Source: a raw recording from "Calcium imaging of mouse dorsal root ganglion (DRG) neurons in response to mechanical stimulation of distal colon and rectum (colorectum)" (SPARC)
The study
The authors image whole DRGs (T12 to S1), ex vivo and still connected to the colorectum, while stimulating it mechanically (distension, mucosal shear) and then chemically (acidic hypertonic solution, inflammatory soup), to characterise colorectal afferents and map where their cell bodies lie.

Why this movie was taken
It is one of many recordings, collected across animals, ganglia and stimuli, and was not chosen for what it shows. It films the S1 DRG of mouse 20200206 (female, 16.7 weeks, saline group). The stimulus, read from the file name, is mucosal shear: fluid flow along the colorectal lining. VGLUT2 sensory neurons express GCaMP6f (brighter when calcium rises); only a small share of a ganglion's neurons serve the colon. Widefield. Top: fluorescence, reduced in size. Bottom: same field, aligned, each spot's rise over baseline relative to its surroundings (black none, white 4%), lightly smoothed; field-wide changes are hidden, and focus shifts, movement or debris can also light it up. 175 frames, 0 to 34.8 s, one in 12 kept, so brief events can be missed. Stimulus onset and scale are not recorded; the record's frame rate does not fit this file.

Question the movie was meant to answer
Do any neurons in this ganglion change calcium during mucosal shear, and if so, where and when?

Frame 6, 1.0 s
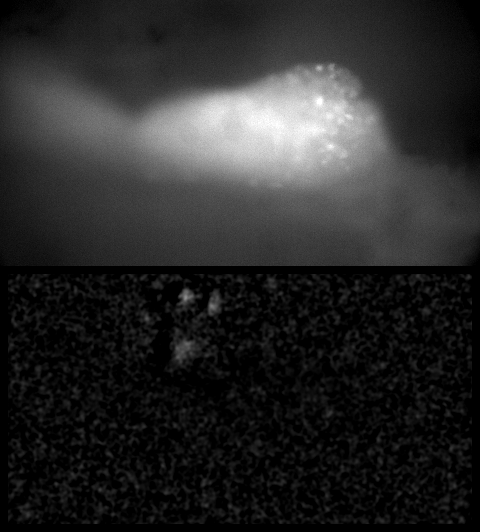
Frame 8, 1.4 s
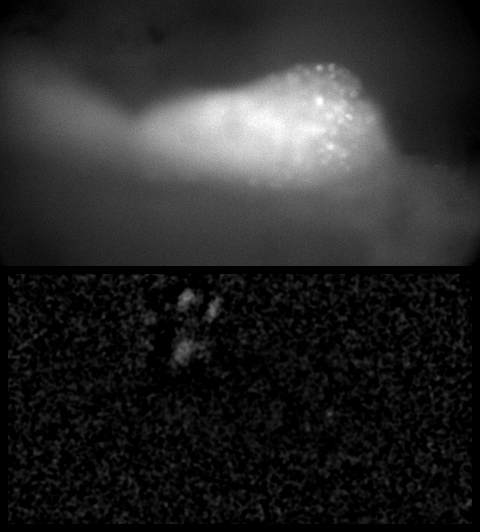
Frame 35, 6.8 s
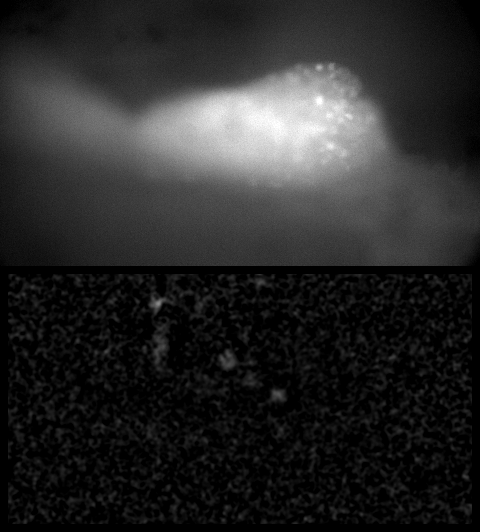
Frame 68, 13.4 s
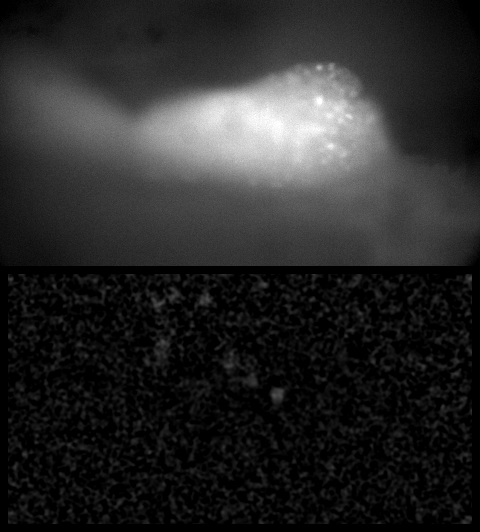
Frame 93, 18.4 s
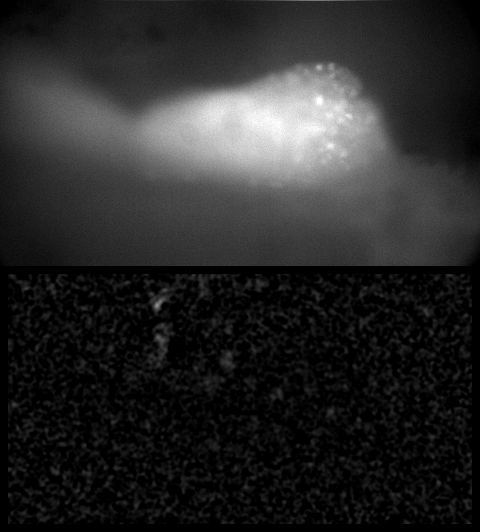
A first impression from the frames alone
A small set of neurons raises calcium when the ganglion is first displaced, then falls quiet while the rocking goes on. Seen: round, fixed spots appear within about 0.5-2 s of the first displacement (5.4-6 s). The middle site lasts to about 19 s and is absent at 19.8-24.8 s, although the ganglion is still being rocked. Frames in the same rocking phase argue against pure movement: at 6.8, 14.8 and 20.8 s the patches at the margin and in the bath sit in the same pushed position, yet the middle site is bright in the first two and absent in the third. Inference: these are shear-sensitive afferents that adapt or fatigue. Rises are only about 1-2.5% and most cells are out of focus, so the true calcium changes are probably larger.

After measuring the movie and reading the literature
Gut-sensing neurons respond to flow, then fade
When fluid is run through a mouse's large bowel, the same four or five nerve cells in one sacral ganglion brighten as the flow begins in three recordings, and most then dim while the tissue is still being moved, though only some go completely quiet.

Five neurons in this sacral ganglion respond when flow through the colon begins, and most dim while the ganglion is still rocked. No flow or pressure was logged, so why they dim is untested.

Displacement starts at 5.4-5.6 s and lasts to about 27 s. The clearest cell, d, climbs to 1.7% over its surroundings between 5.2 and 6.4 s. In the movie where the sites were chosen, 6 of 6 rise. The fair test is the other two shear recordings of the ganglion: sites a-e rise in 9 of 10 site-trials, but site g, the reader's cell low in the resolved cluster, in 0 of 2. Response maps correlate 0.51-0.70 across the three shear movies and about zero with another mouse's.

Fading is common, silence is not. Of 15 rising site-trials 13 fall, but only 5 reach the level of random positions by 20-26 s. In the main movie c, d and g do; a and e stay raised, and b does not decline. At matched displacement d is 1.26% brighter early than late (SE 0.07), although rocking is undiminished.

Could processing have made this? For c and d, no: an unaligned, uncorrected core-to-ring ratio gives the same rise and fall. For marginal site a, edge movement inflates the plain ratio, so its size is uncertain. Keeping one frame in 12 can hide single spikes; I judge it unlikely to create a ten-second rise. Reduced 8-bit frames and out-of-focus light limit amplitudes.

Adaptation of the endings is my preferred cause, at only 50%. Bleaching and run-down are unlikely because c and d rise again to later distension steps. Against adaptation, d half-decays at 16.2, 14.2 and 8.4 s in three trials, a rises again late in two, and in lyr2 the fall coincides with a drop in displacement. A changing stimulus stands at 38%.

'Shear-sensitive' is too narrow. In distension lyr3, c and d each pass 3 of 4 steps, short of the authors' all-four rule for muscular-mucosal cells; in lyr2, d does not track displacement. Responses to both stimuli would still sit awkwardly with the lab's 2019 report of no such cells in S1, but a pressure transient at flow onset could explain them.

The source paper plots shear-evoked transients and classes; the text I read does not describe fading. Brief bursts to mucosal stroking are established. What is left is a time course for five cells in one ganglion of one animal. Full-rate data with logged flow and pressure would separate adaptation from a fading stimulus.

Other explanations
1. The stimulus at the lining fades or changes (flow drops, colon settles, filling stretches the wall), about 38%. For: in lyr2 displacement falls from 1.0 to 0.4 px at 12-13 s, as c, d and e fall; decay time of the same cell differs between trials; c and d respond to distension. Against: displacement barely changes in lyr3 and lyr1. Displacement is only a proxy for flow.
2. Movement, focus or processing artefact, about 4% for c and d, higher for a and g. Against: d's rise and fall survive without alignment or ring fit (plain core/ring ratio 1.21 then -0.16; c 1.01 then 0.19); phase matching. For: the plain ratio of marginal site a is 5.09 then 4.28 against 1.83 then 1.14 corrected, so edge movement contributes strongly and its size depends on the correction; g sits by a bright neuron with a negative spot nearby and does not repeat.
3. Traction on the ganglion rather than gut input, about 5%. Against: rocking outlasts the response; few fixed cells. Needs nerve section to exclude.
4. Bleaching or saturation, under 3%: local ratio, a persists, late distension rises.
5. Spontaneous activity, under 3%: rise soon after the first movement in three of three shear movies.

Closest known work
Nearest: PMC6513768 (opened; same lab, 2019). Same: GCaMP6f in VGLUT2 DRG neurons, shear and graded distension; Fig 3C plots a typical shear response (not viewable). Differs: classes cells, no time course in the passages read; reports no muscular-mucosal afferents in S1.
PMC7991386 (opened; source). Same assay; pools L5-S1.
PMC6288476 (opened by keyword passages; review). Mucosal afferents fire a brief burst to stroking; muscular/mucosal afferents are about 25% of mechanosensitive pelvic afferents. Differs: stroking, not sustained flow.
PMC3791392 (not opened, abstract): firing of afferent endings in mouse colon to stretch, not shear.
Left as new: only the time course of soma calcium during continuing flow, for five cells in one ganglion, two of them also rising with distension.

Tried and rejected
Motion: tested by ring-fit correction, phase matching, high-pass coupling, null grids, an unaligned plain ratio and blind site selection; rejected for c and d, partly contributes at a.
Came out against the reading: b does not fall in main or lyr2; g repeats in 0 of 2; c absent in lyr1; 10 of 15 rising site-trials stay above null late; 4 of 9 blind lyr2 sites do not rise in main, including the third strongest (329,140).
Distension lyr3, step minus preceding gap (null positions as large, of 431): d 0.90, 0.90, 0.27, 0.94 (2, 0, 49, 1), step 3 fails; c 0.78, 0.46, 0.48, 0.11 (2, 6, 6, 132), step 4 fails; a passes 2 of 4; b and h favour step 1 (h); e none. Distension lyr2: d does not track displacement (r = 0.32; 0.30% at 20-22.4 s, 2.27% at 23-25 s) and itself declines within step 1 (2.86 to 2.07%).
Site f (292,133) inconsistent, dropped. Movie lyr1_2 not opened (limit). Searches found nothing closer.

